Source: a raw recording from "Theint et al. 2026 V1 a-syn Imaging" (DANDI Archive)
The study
Thy1-jRGECO1a mice received alpha-synuclein pre-formed fibrils, which seed aggregates, or a control solution in primary visual cortex (V1), and were imaged awake through a cranial window over the following months. The authors ask how cortical alpha-synuclein pathology affects spontaneous and visually evoked neuronal activity.

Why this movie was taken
It is one of many recordings, not chosen for its content. Mouse 122, awake and head-fixed, 4 months after injection; the file does not say which injection. Upper layers of V1; depth not given. jRGECO1a brightens in neurons and their processes when they fire; it does not report aggregates. Left: fluorescence, fixed contrast. Right: dF/F in the same field against each pixel's 30th percentile in this clip, black 0% to white +60%; faint flickering grain is photon noise. By protocol, gratings drifting in one of 8 directions were shown to the opposite eye for 1 s, with 3 s gray between; onset times and directions are not in the file. The 59.6 s excerpt has 150 frames 0.4 s apart, each averaging 4 raw frames (10 Hz), which blurs fast events. Frames are rigidly aligned; motion in depth remains. Pixels 1.1 µm; orientation may be rotated or mirrored.

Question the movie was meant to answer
Does fluorescence in this field change during grating presentation, and if so where, when and by how much?

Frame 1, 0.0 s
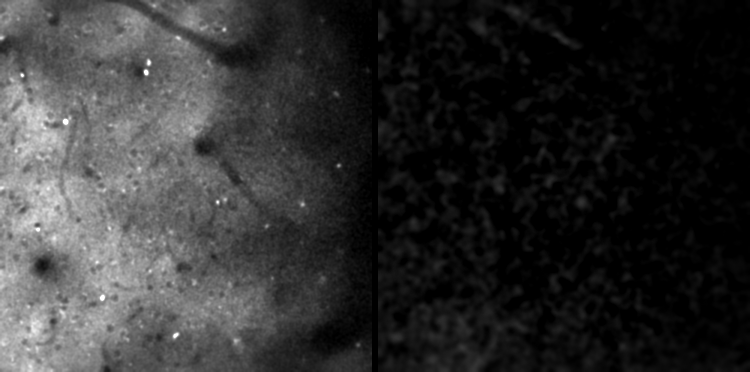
This is upper-layer visual cortex in an awake mouse, where axons, dendrites and cell bodies of Thy1-expressing neurons, mostly pyramidal cells in such lines, carry jRGECO1a. When a neuron spikes, calcium enters through voltage-gated channels, binds the indicator and raises its fluorescence within tens of milliseconds; pumps and buffers then clear it over hundreds of milliseconds. In healthy V1, a drifting grating drives direction-selective subsets of neurons through thalamic and recurrent input, while arousal and running can raise activity across the whole network. The experiment asks whether alpha-synuclein pathology alters that balance, though this mouse's injection is not given.

Here the labelled neuropil forms a diffuse haze, interrupted by blood vessels, which lack indicator and absorb light, and by small dark profiles that are probably capillaries in cross-section or weakly labelled somata. The compact bright spots have no matching dF/F signal, so they are not evidently firing; some are probably indicator trapped in lysosomes, as reported for jRGECO1a, and they cannot be read as synuclein aggregates.

The network sits near its baseline: dF/F is almost all photon noise, with no cell clearly active. The faint streak along the upper vessel is more likely slight movement or a diameter change than firing.

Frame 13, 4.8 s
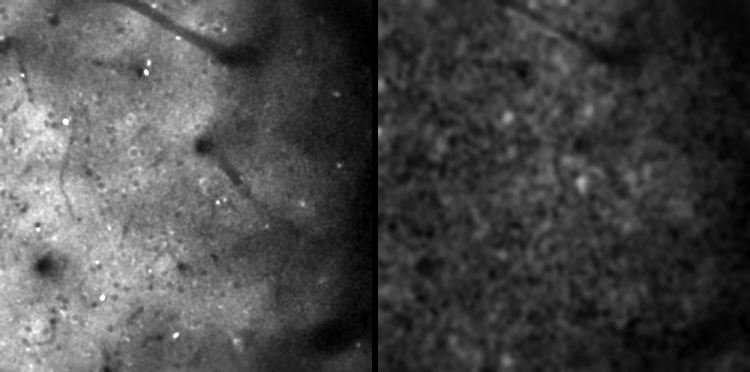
The network is activated twice across the field, about 4 s apart. The neuropil rises together by about 7-8% at 0.8-1.2 s, and a few isolated soma-sized spots brighten within that rise, clearest at 1.2-1.6 s, so these cells probably fire with the network rather than alone. At 2.0 s the whole field falls by about 8% within 0.4 s to slightly below baseline, with one spot faintly left. From 4.0 s the neuropil climbs again, reaching about 13% at 4.8 s, and several cell-sized spots rise further. Some of these match faint rings in the fluorescence, as expected of somata whose calcium-loaded cytoplasm surrounds an indicator-poor nucleus.

The diffuse rise probably sums calcium in many axons and dendrites. Stable compact bright profiles do not brighten in proportion to the tissue, which argues against a uniform brightness change, and dark vessels gain little light in absolute terms, which argues against screen light reaching the detector. The bright edge of the large vessel suggests slight movement as well.

The rises at 0.8 and 4.8 s match the grating cycle. One interval cannot separate a visual response from an arousal-linked or spontaneous event.

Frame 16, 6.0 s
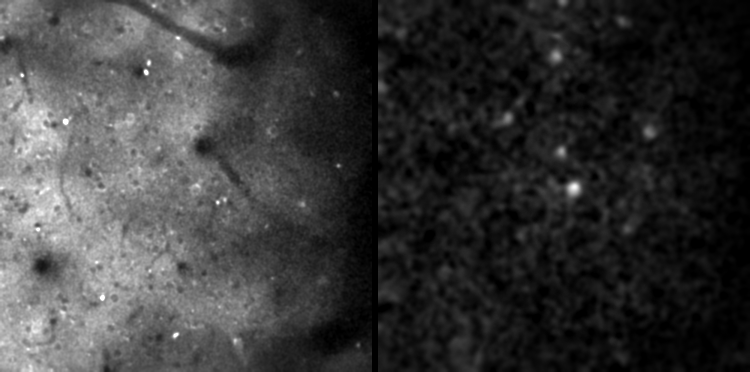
The shared activation breaks up into a sparse, staggered set of strongly active neurons. At 5.2 s the neuropil is still raised, by about 13%, as several cell bodies brighten. By 5.6 s the neuropil is falling while the strongest central cell reaches about +60% or more. At 6.0 s the neuropil has halved to about 5%, that cell is still near its peak, several others are fading, and a late riser stands out beyond the head of the central vessel. Each soma probably fired a burst, and its calcium outlasts the brief diffuse signal because it spiked later or more, or because a soma clears calcium more slowly than thin processes.

The central spot shifts by about a cell width between 5.2 and 5.6 s while others stay in place, so two neighbours probably fired in turn. Vessels, capillaries and stable compact profiles keep their contrast to within several percent, so a change of focus is unlikely to explain the sequence.

Selective firing after a diffuse rise lasting about 1 s would fit a grating response, but a spontaneous event could look the same.

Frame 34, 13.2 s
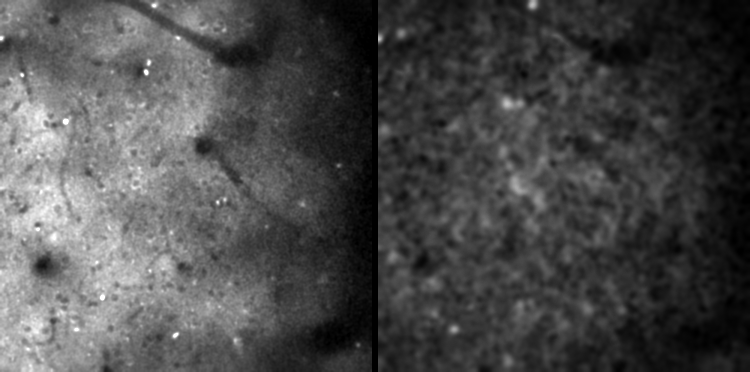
The network subsides only partly, then enters a second broad activation that recruits new cells together with some from the first. By 7.2 s most of the earlier somata have dimmed as calcium is cleared, though one central cell lingers. The neuropil stays weakly raised, by about 5-7%, from 7.6 to 9.6 s, then drops to its floor within 0.4 s at 10.0 s. It jumps from about 2% at 11.6 s to 11% at 12.0 s and reaches about 15% at 13.2 s.

At least three spots bright at 4.8-5.6 s brighten again at 11.2-12.8 s: one in the upper centre, one below the head of the central vessel and one beyond the upper vessel. The brightest spots at 13.2 s, a close pair in the upper centre and an irregular central patch, are neighbours that were quiet before. Overlapping but unequal sets would fit gratings of different directions driving differently tuned cells, but so would spontaneous recruitment.

The sharp fall at 10.0 s comes 4 s after the fall at 6.0 s and 8 s after that at 2.0 s, which fits the grating cycle ending the activity. The step at 12.0 s comes nearly 1 s earlier in the cycle than the first two rises, so arousal or movement may be adding to it.

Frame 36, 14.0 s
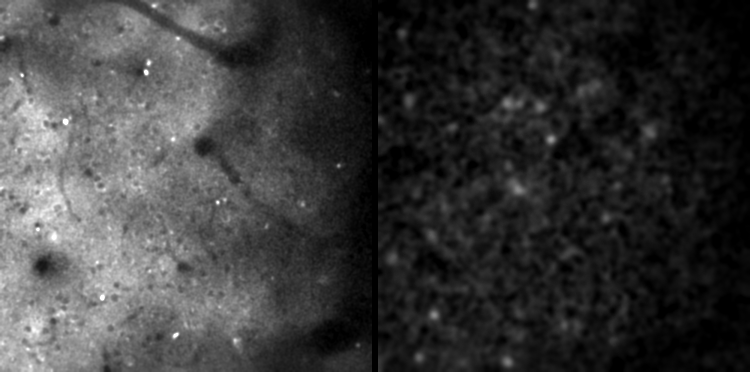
The shared activation winds down and leaves a sparse set of bright cells, the same sequence as in the first event. The neuropil is slightly lower at 13.6 s, about 13%, and halves to about 7% by 14.0 s, so it is falling but not yet at its floor. The central cell and the upper-central pair stay above the neuropil, probably because their somata fired more or clear calcium more slowly than thin processes.

At 13.6 s, two central cells stand out as rings in the fluorescence that match dF/F spots, supporting somatic calcium. The left one is gone 0.4 s later. That is fast but possible for this indicator, since half-decay times of 110-180 ms were measured in V1 cells of anaesthetised Thy1-jRGECO1a mice [PMC6181368]. A compact bright profile appears beside the head of the central vessel at 14.0 s; one late-firing cell or a local shift could explain it, while the contrast of vessels and stable profiles hardly changes.

The fall at 14.0 s comes 4 s after the one at 10.0 s and 8 s after the one at 6.0 s. Activity is therefore being cut off at the same phase of a 4 s cycle, as gratings of fixed length would do, although the size of the response varies.

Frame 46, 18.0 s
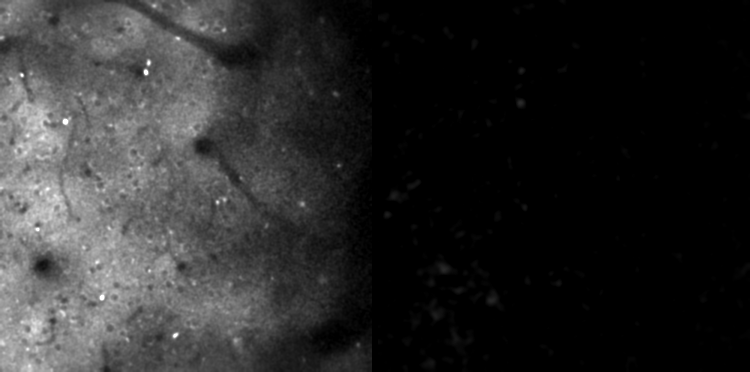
The network quietens after the second event, then makes two modest shared rises before falling below baseline. The upper-central pair has nearly gone by 14.8 s, when the neuropil first reaches its floor. The neuropil then rises by about 7% at 15.2-15.6 s, falls to about 2% at 16.4 s and rises again to about 6% at 16.8-17.2 s. Single spots brighten briefly meanwhile, such as one in the upper field at 15.6-16.0 s.

The second rise starts 4 s after the 12.8-13.2 s peak and 12 s after the 4.8 s one, so it fits the grating cycle. The first rise does not, and is more likely spontaneous or arousal-linked. In awake mice arousal and running raise V1 activity and the gain of visual responses [PMC6562203]. A patch beside the central vessel at 16.8-17.2 s may partly reflect slight displacement.

By 18.0 s almost the whole field is about 4% below baseline, apart from weak patches at lower left. This fall again comes 4 s after the last one. The baseline is a low percentile of the same recording and includes ongoing firing, so a pause in that firing can take the tissue below it. Capillaries and stable compact profiles keep their contrast, which makes a focal shift an unlikely cause.

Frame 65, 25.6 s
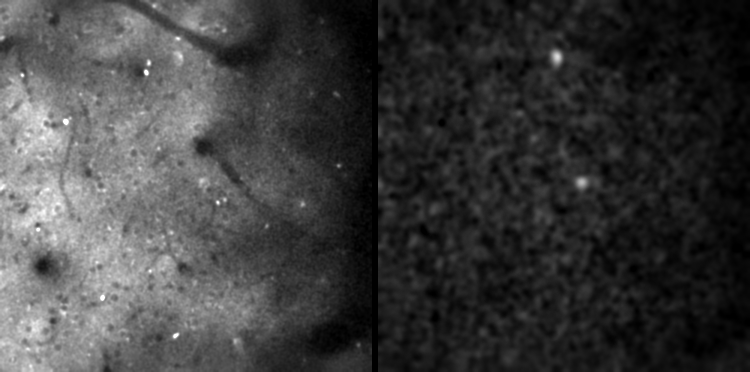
The network first sinks deeper, to about 8% below baseline at 18.4 s, recovers over about a second and stays largely quiet until another shared activation with two strongly recruited cells. At the low point the vessels and stable compact profiles keep their contrast, so the diffuse signal alone fell, as a pause in ongoing firing would do. The neuropil lifts briefly by about 4% at 20.8 s, and by only about 2% at 23.6 s. A few cells brighten singly, such as one below the central vessel's head at 22.0 s and one beyond the upper vessel at 23.2-24.8 s.

By 25.6 s the neuropil is raised across most of the field by about 8%. Two spots, one just below the upper vessel and one below the central vessel, rise much further and match rounded, soma-sized profiles in the fluorescence, so both neurons probably fired bursts. Both were also among the bright cells at 5.2 s, so part of the responsive set is recurring, as expected if similar input returns.

The compact bright profiles at left stay dark in dF/F as their surroundings rise, which supports calcium-insensitive, perhaps lysosomal, indicator.

The lift at 20.8 s comes 4 s after the one at 16.8 s, which fits the grating cycle. The rise at 25.6 s is a little late for it, and the weak one at 23.6 s is off it, so spontaneous or arousal-linked activity probably contributes too.

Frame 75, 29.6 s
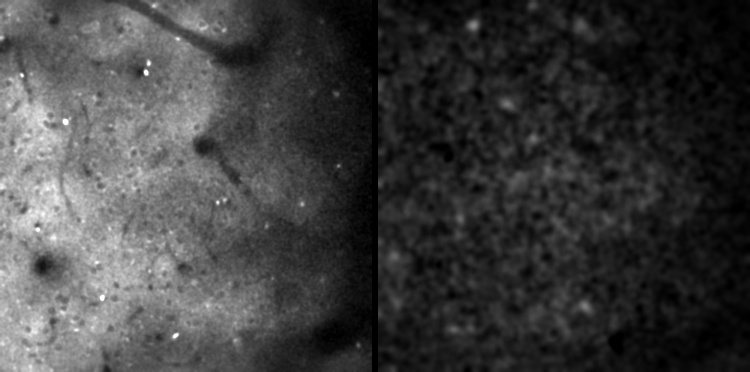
The network completes one brief activation, rests for about two seconds and starts another with different cells. Both strong somata are still bright at 26.0 s, and by 26.4 s they have fallen to about a third or less as the neuropil returns almost to its floor, so calcium from this burst largely cleared within about half a second. That fits the fast decay known for this indicator in Thy1 mice [PMC6181368]; the cells that lingered after the earlier events probably kept firing. Only faint single spots follow, at 27.6 s for example.

The neuropil lifts slightly at 28.8 s, then jumps by 5% at 29.2 s to about 8-9% through 29.6 s, most in the centre, with several modestly bright, scattered cells. The one at upper left matches a ring in the fluorescence, as expected of somatic calcium. One of the upper-central pair from 13.2 s brightens again. The pair from 25.6 s stays quiet, which would fit a different grating direction, but also spontaneous recruitment.

The peak comes 4 s after the one at 25.6 s and 16 s after the one at 13.2 s, which strengthens the case for grating drive, though without onset times it stays unproven.

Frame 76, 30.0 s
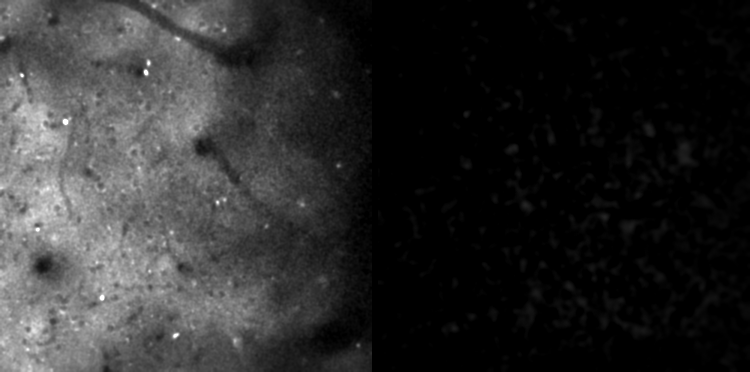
The shared activation ends abruptly, with the neuropil falling by about 10% within 0.4 s to about 2% below baseline across almost the whole field. The scattered cells lit at 29.6 s fade too, including the upper-left soma, leaving no convincing active neuron. Loss of the common drive followed by fast clearance probably explains this, since thin processes empty quickly and these cells were only modestly active.

Baseline here is a low percentile of the recording, not silence, so tissue can go below it when ongoing firing pauses. Withdrawal of the stimulus, perhaps with brief inhibition after it, would do this; inhibition is not reported by this indicator. Rings in the upper field, capillaries and stable compact profiles keep their contrast to within a few percent, so a shift of the focal plane is an unlikely explanation. The faint grain left toward the right and lower right may just be noise, which is larger where the tissue is dim, rather than lingering activity.

The fall comes at the same phase of the 4 s cycle as those at 2.0, 6.0, 10.0, 14.0 and 18.0 s. So regular an ending supports drive by a stimulus of fixed length.

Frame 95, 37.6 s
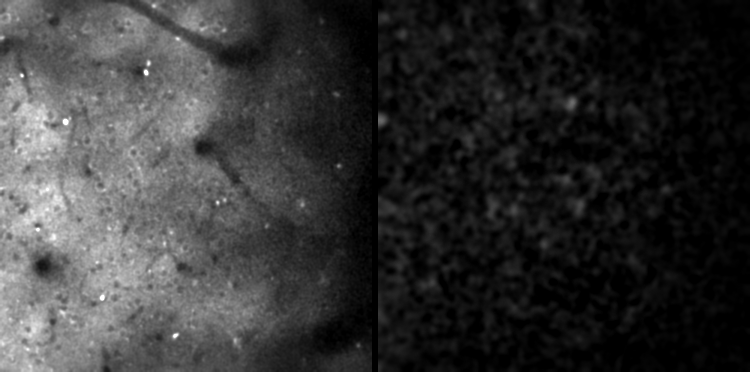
The network stays mostly quiet for over six seconds, with sparse firing and one very weak shared lift, then shows another weak shared rise. After the 30.0 s low, single soma-sized spots brighten in different places: one near the upper vessel at 31.2 s and one below the head of the central vessel at 36.4 s, each brief, and one beyond the upper vessel that stays up from about 31.6 to 32.8 s. This is expected of separate neurons firing without common drive.

The neuropil lifts by only about 2% at 33.2 s, then drops to about 3% below baseline at 34.0 s. It fluctuates near baseline, reaching about 2% at 35.2 s, before rising by about 4% at 37.2-37.6 s across the left and centre, with one modest spot in the upper centre. This probably sums weak calcium entry in many processes, but it recruits far fewer cells than the first two strong events.

The lifts at 33.2 and 37.2-37.6 s follow the 29.2-29.6 s activation at 4 s steps, and the fall at 34.0 s comes 4 s after that at 30.0 s. Grating responses that have become weak, because of direction or lower arousal, would fit, though 33.2 s alone would not stand out from the similar lift at 35.2 s.

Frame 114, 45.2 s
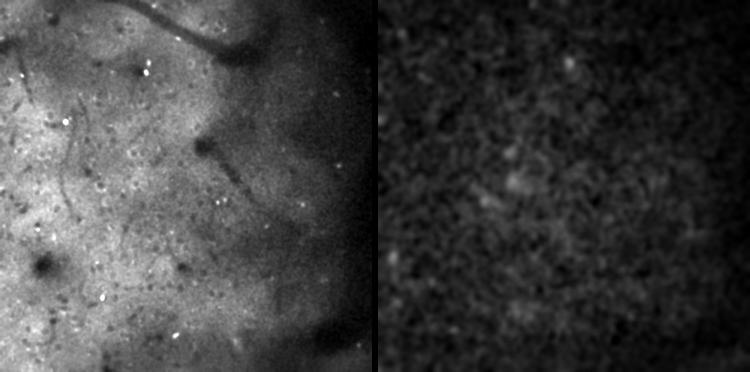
The network falls abruptly to its deepest low, recovers, makes a weak shared rise and then enters a broader activation. At 38.0-38.4 s the whole field drops to about 10% below baseline, down by 11% in the first 0.4 s, and is almost recovered by 39.2 s. Compact bright profiles and vessels keep their contrast through this low, so a pause in ongoing neuropil activity explains it better than lost focus or light. The neuropil lifts by about 4% at 40.8-41.2 s and sinks again by 42.0-43.2 s, when a single compact profile above the round vessel at left brightens alone.

Activity is still at baseline at 44.4 s and reaches about 8% at 44.8 s and 9% at 45.2 s, so most of the rise develops within 0.4 s. It covers nearly the whole field and probably sums calcium in many processes. Two cells are already strong at 44.8 s, one central and one at the left edge; at 45.2 s a cluster of central cells and one cell below the upper vessel stand out. The central cell also fired at 13.2-14.0 s.

The rises at 37.2-37.6, 40.8-41.2 and 44.8-45.2 s are about 4 s apart and continue the earlier phase. The fall at 38.0 s also matches earlier falls. This strengthens the case for grating drive, with response size varying by direction or state.

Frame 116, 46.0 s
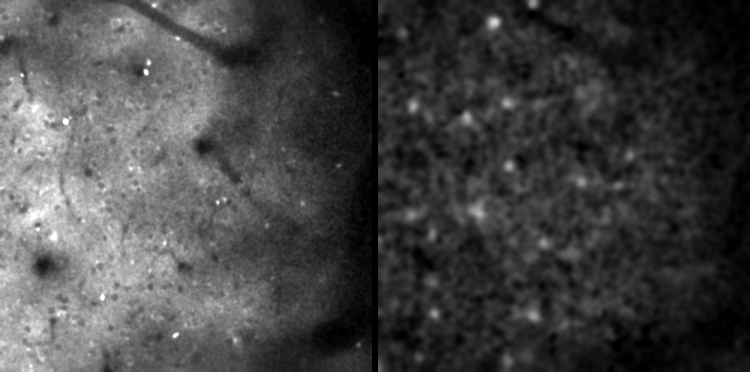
The shared activation continues through 46.0 s, having begun at 44.8 s, and the set of bright spots turns over within it. At 45.6 s the neuropil is at its highest for this event, about 13%, so calcium entry into many processes probably continues. The central cells from 45.2 s dim, and one upper-central spot appears and holds its place into 46.0 s. The same spot brightened at 13.2-14.0 and at 29.2-29.6 s, so it is a good candidate for a neuron recruited repeatedly.

By 46.0 s, while the neuropil is still near 12%, more than a dozen small spots stand out at once across the left and centre. About ten positions bright during this event were also bright at 12.0-14.0 s, far more than random placement would give, so staggered recruitment of recurring cells probably explains many of them. Movement probably adds others: the fine structure departs most from its average in this frame, stable compact profiles lose about a tenth of their contrast, and one central spot has a dark partner beside it, as displacement would give. The rings in the upper field and the long left capillary do not fade measurably. The neuropil rise is therefore firmer evidence of network drive than any single spot.

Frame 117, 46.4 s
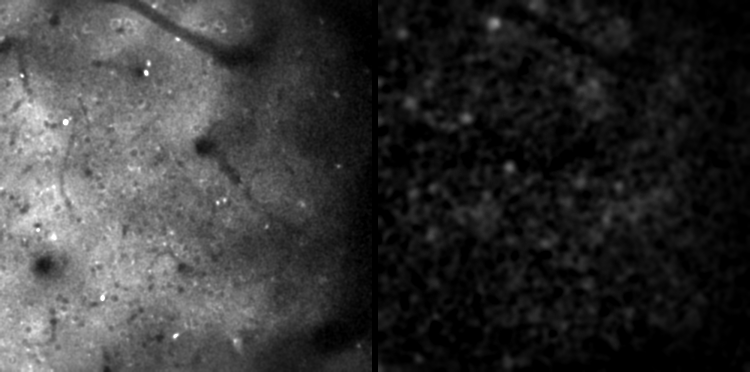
The shared activation ends. The neuropil drops from about 12% to about 4% within 0.4 s across almost the whole field, leaving only a weak residue in the centre and to its right. Firing has probably stopped or slowed, letting pumps and buffers clear calcium from thin processes.

Movement explains this fall poorly, because the rings in the upper field, the long left capillary and the larger vessels keep nearly the same contrast as at 45.2 s, when the neuropil was high. The fine structure only partly returns toward its average after the jolt at 46.0 s, so small movement may still contribute to individual spots.

Several spots from 46.0 s persist in place but dimmer, notably one beside the upper vessel, one upper-central and one central. Lingering somatic calcium would fit these, and is the order seen after the first two strong events. The spot above the lower central dark profile dims as its compact bright profile fades from the fluorescence, so it remains doubtful.

The fall comes within one sampling step of the phase at which the earlier activations ended.

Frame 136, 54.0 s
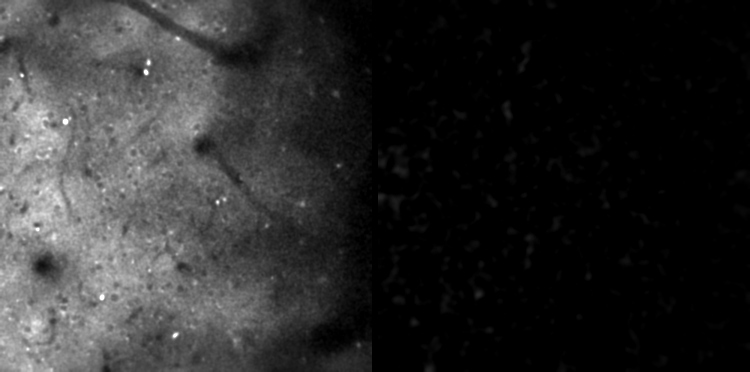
The network goes quiet, makes a weak shared rise, empties again and then activates slightly more strongly. A soma-sized spot beyond the head of the central vessel brightens at 48.4-49.2 s while the neuropil lifts to about 5% at 49.2 s. At 50.0 s the field drops by 8% within 0.4 s to about 5% below baseline, and it stays near its floor until 51.6 s. The neuropil then rises to about 6% by 52.8 s, with a few stronger spots, and sinks to about 1% by 53.6 s. This probably sums calcium in many processes under a common drive. The upper-field rings and long left capillary keep their contrast, so focal motion explains it poorly.

The brightest spot, above the round vessel at left, appears at 52.4-52.8 s between two compact profiles that are always there, and has no earlier counterpart. A brief local calcium signal or a small shift could produce it. A recurring upper-central cell fires at 53.6 s, as the neuropil has already fallen.

By 54.0 s almost everything is again slightly below baseline, by about 2%, with rings and capillaries unchanged.

Peaks at 37.6, 41, 45.6, 49.2 and 52.8 s fit a roughly 4 s cycle. This further supports grating drive, with variable strength, though arousal or stimulus-locked movement is not excluded.

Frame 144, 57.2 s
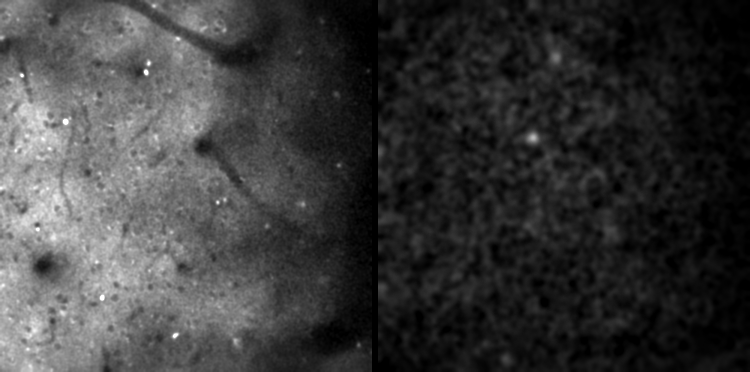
The network falls quiet, then enters another shared activation as the gray-to-grating cycle would predict. After a faint lift of about 2% at 54.4-54.8 s, the neuropil empties to about 2-3% below baseline by 55.6-56.0 s, then rises across nearly the whole field to about 5% at 56.8 s and 7% at 57.2 s. Rings and capillaries keep the same contrast from the low to the peak, so the low is good evidence of genuine network quiet and focal change explains little of the rise.

One cell below the upper vessel brightens at 55.2 s, fades, then brightens again in place by 57.2 s, as expected of a neuron firing both sparsely and with the network. The strongest spot at 56.8 s, below the central vessel's head, is gone 0.4 s later as another appears beside that head. Successive brief bursts fit, given the fast indicator. The cell below the upper vessel and the one below the vessel head are the same two that dominated at 25.6 s, and both also fired in the first event, so the network is re-using part of its responsive set.

The rise follows the previous one by 4 s, extending the run that supports grating drive, though stimulus-locked arousal or movement remains possible.

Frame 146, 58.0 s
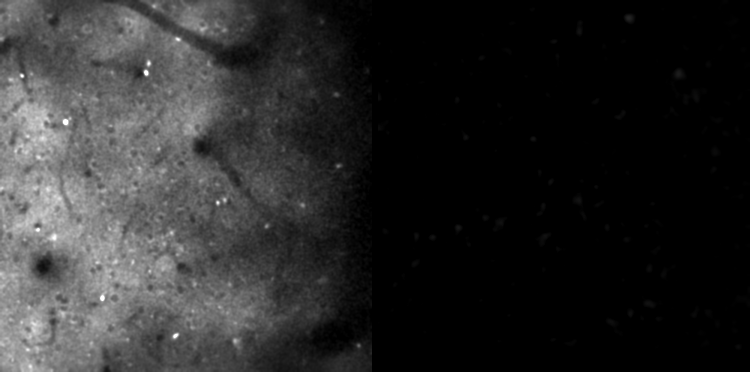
The shared activation winds down from the neuropil first, leaving a few cells active, and then the whole field drops below baseline. By 57.6 s the neuropil has fallen partway, to about 4%, while the cell beside the central vessel's head gets brighter and the one below the upper vessel persists. A weaker spot also appears along the central vessel. This is the order seen after the first two strong events, probably because strongly firing somata hold calcium longer than thin processes. The cell beside the vessel head matches a soma-sized bright profile in the fluorescence and holds its place, so it is a good candidate for a burst.

By 58.0 s almost nothing remains, even of that cell. Losing so strong a signal within 0.4 s is steep but possible, since half-decay times of 110-180 ms were measured for this indicator in V1 cells of anaesthetised Thy1 mice [PMC6181368]. The neuropil falls by about 9% in the same step, to about 5% below baseline, while rings, capillaries and stable compact profiles keep their contrast within noise. A sudden end of firing therefore explains this drop better than depth motion. It comes at the same phase of the 4 s cycle as the falls at 30.0, 34.0, 38.0, 50.0 and 54.0 s, as the end of a grating would.

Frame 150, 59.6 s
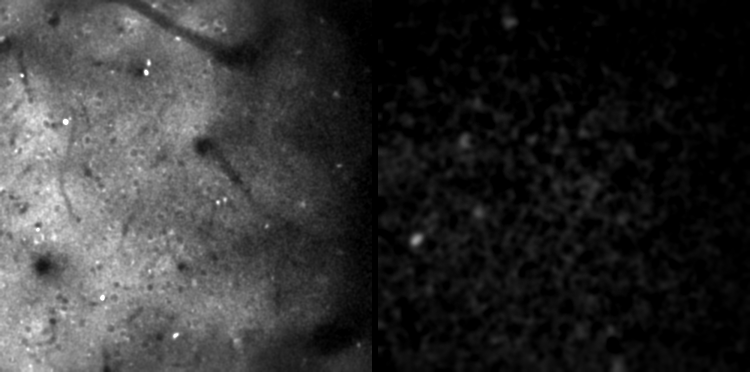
The network ends the clip with one more shared rise outside the grating rhythm and weak activity after it. From the 58.0 s low it recovers by 58.4 s, when two spots brighten, one of them the recurring cell below the central vessel's head. The neuropil reaches about 6% at 58.8 s, as large as the 57.2 s response, and sinks by 59.2 s, except for a faint horizontal band. Such a band can come from movement during line scanning, or from activity that changes while the frame is being scanned. This rise comes about 2 s after the one at 56.8 s, off the roughly 4 s cycle, so a spontaneous or arousal-linked event is more likely than grating drive; the next predicted response falls after the clip ends.

At 59.6 s the strongest spot lies above the round vessel at left, where a pair of bright profiles appears for this frame only. It lies about 15 µm from the steady compact profile there, so it is not that profile returning, but one frame cannot tell a firing cell from a local shift. A weak crescent to the right of the long left capillary could be somatic cytoplasm around a nucleus.

Overall, recurring rises and sharp falls at 4 s intervals are consistent with grating responses of variable size, with occasional spontaneous events between them; without onset times, stimulus-locked arousal or movement remains possible.

